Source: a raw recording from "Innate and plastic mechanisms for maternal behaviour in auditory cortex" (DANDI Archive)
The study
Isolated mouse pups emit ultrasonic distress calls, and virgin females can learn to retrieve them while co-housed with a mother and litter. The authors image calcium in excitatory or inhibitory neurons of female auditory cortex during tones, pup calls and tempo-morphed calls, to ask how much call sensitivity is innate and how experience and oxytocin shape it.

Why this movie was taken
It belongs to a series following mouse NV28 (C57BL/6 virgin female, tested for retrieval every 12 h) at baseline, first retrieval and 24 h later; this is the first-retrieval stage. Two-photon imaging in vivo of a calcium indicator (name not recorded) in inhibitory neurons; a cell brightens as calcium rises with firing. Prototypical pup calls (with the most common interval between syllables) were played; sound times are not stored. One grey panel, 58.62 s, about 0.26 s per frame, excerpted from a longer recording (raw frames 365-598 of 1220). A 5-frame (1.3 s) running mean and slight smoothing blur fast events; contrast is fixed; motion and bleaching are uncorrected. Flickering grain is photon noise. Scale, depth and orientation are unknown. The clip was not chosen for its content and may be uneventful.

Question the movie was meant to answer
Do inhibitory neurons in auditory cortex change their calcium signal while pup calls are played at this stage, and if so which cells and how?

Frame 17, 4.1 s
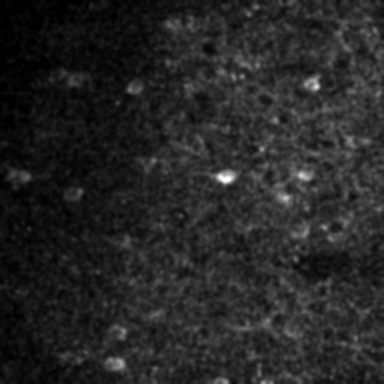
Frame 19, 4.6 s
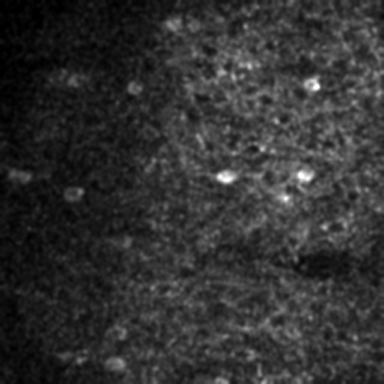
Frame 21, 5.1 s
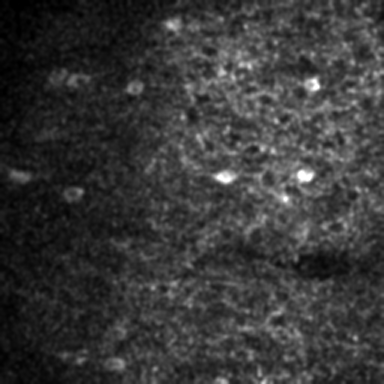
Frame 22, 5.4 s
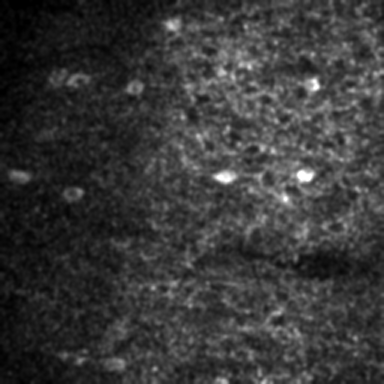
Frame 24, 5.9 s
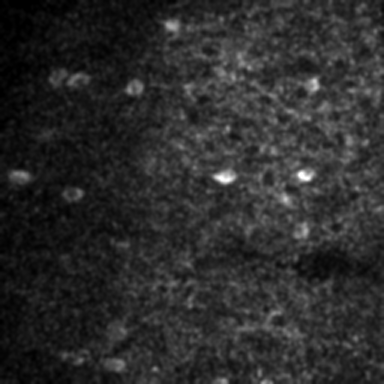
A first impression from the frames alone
Four discrete shared calcium rises in somata and fine neurites, each lasting one to two seconds. Frames show the mesh and several widely separated inhibitory somata brightening together near 5, 39, 49 and 52.5 s while the vessel-like gap stays dark. The notes measured the mesh gain at about 87, 53, 39 and 40%. Ordinary drifts between episodes leave the mesh nearly flat. Inference: a common excitatory or state-related volley recruits much of the inhibitory population. The cause (call, arousal, movement) is unknown, and refocusing contributes.

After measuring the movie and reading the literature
Inhibitory neurites flash together in four brief bursts
In one recording of a mouse played pup calls, the fine branches of inhibitory brain cells, with between two and eight of twelve cell bodies, brightened together four times for about a second each in much the same fine pattern, but what set this off could not be tested.

Two things could not be tested: what triggers these events, because sound times and behaviour are missing, and whether a special focal plane is visited during them, because there is no structural channel.

Inhibitory neurons of auditory cortex are commonly pictured as responding cell by cell. In this one-minute clip from a virgin female that had just begun retrieving pups, the largest signal is shared. The fine mesh of inhibitory processes brightens four times, near 5.4, 38.9, 48.6 and 53.0 s, by 81, 49, 38 and 39%, over a background varying by about 4-5%. A looser cut adds one 12% bump. The film's 1.3 s averaging lengthens the events; most of each occupied about 0.5-1.5 s.

The rises are strongest above the vessel-like gap but extend below it and to the left, and are small in the gap. Somata take part selectively: after local background subtraction, 8, 5, 2 and 5 of 12 rise. Only two, the soma right of the central neuron and the one at the top, join every time. The brightest central neuron and a lower-left cell do not rise. 'Most somata' therefore describes only the first event.

Focus is the serious rival. One soma gives way to an oblique neurite, and three of four events depart from baseline structure more than any quiet frame. Against focus as the main cause, the most altered quiet frames change the mesh by only -1.5 to +7.7%, all 40 unlabelled dark cell bodies stay dark in place, and a focus-sensitive spot wanders on its own schedule, though it is low at the third event. Gain changes and stray light fail because cells differ and the gap gains little.

The fine texture appearing in one event reappears in the other three (score 0.30-0.37; quiet maximum 0.165), rising and falling with the gain. I infer that much the same processes are recruited each time.

Brief rises occur in two of five other movies, both from this mouse. A day later in the same field only 1, 0 and 2 of 12 somata joined, and the strongest rise had a different fine pattern with thick dendrites lit. Peaks do not follow a 20-frame rhythm. Movement or arousal, calls and spontaneous synchrony all remain.

The source paper could not be opened; its abstract reports inhibitory call responses, not mesh volleys. The nearest opened result is synchronous bursts in striatal interneuron neuropil (PMC6338468); joint recruitment of VIP cells is also known (PMC9683790). This is a new instance of a familiar kind.

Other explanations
1. Refocusing as main cause, about 12%. FOR: departure from baseline structure in 3 of 4 events exceeds any quiet frame; a soma changes into an oblique neurite; the focus-sensitive spot is low at event 3 (frame 191, 269 versus median 384); a displaced plane visited only during events would also give a recurring texture. AGAINST: the 12 most altered quiet frames change mesh by only -1.5 to +7.7%, though this control matches the size of departure of only 1 of 4 events; the focus spot cycles without following gain and is at median or above at event 2 (513); 40 of 40 dark cell bodies stay dark in 4 of 4 events with baseline contrast.
2. Laser or detector gain, <1%: central and B2 cells do not follow and gain differs by region.
3. Stray light, <1%: gap +10-15 units, mesh +92 to +271.
4. Neuropil spill into soma regions: not enough for right, top and upper-right cells; possible for faint ones. Ring weight was fixed at 1.
5. Processing: the running mean and spatial smoothing lengthen and blur events but cannot create a mesh rise of 38-81%. Brighter frames have better photon statistics, which can raise texture scores, but does not by itself make four residual patterns agree. The excerpt is 230 of 1220 frames, so event rate is unknown. Single-plane imaging, so no projection.
6. Call-locking: not on one phase of a 20-frame grid (mod 20 = 8, 19, 17, 14; power rank 59 of 66). True trial spacing is unknown and four events are too few, so calls are neither supported nor excluded.

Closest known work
Nearest opened: PMC6338468 (passages), striatal cholinergic interneurons, whose GCaMP neuropil shows field-wide synchronous bursts read as collective activity of the labelled cells. Same: cell-class-restricted neuropil bursts. Differs: striatum, endoscope, freely moving, slow decay, neuropil precedes somata. Left as new: auditory cortex, mixed inhibitory label, and a recurring fine texture in 4 of 4 events of one clip.
PMC9683790 (opened, passages): VIP cells across cortex, including auditory cortex by photometry, recruited together (about 50-60% per trial) by reward or punishment, modulated by arousal and movement. Differs: one subtype, task events, somata.
PMC9279161 (opened, passages): V1 inhibitory subtypes differ in state modulation and locking to synchronised fluctuations. Differs: visual cortex, identified subtypes.
PMC10238096 (opened, passages): cortical cholinergic and noradrenergic axons follow whisking and walking; VIP-ChAT somata are heterogeneous.
PMC8387235 (opened, passages): same co-housing paradigm, auditory-cortex photometry; passages read show no inhibitory mesh.
PMC6751373, PMC8058405 (openings only, not opened): movement and VIP effects in auditory cortex.

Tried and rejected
A check failed on a function argument and a check returned no output; both were redone. A 20-frame (5.12 s) trial rhythm, suggested by 1220 and 420 being multiples of 20, was not supported. Event texture against the bright-dendrite rise 24 h later: slightly negative (-0.05 to -0.07, null SD about 0.02), so no match; a weak positive match (0.04-0.07) to one other time there was not pursued. Event-locked suppression of the central cell: it dips after several events but also near 23 and 33 s, and follows vertical shift (r=0.62), so motion is likelier. Travelling wave: not resolved.

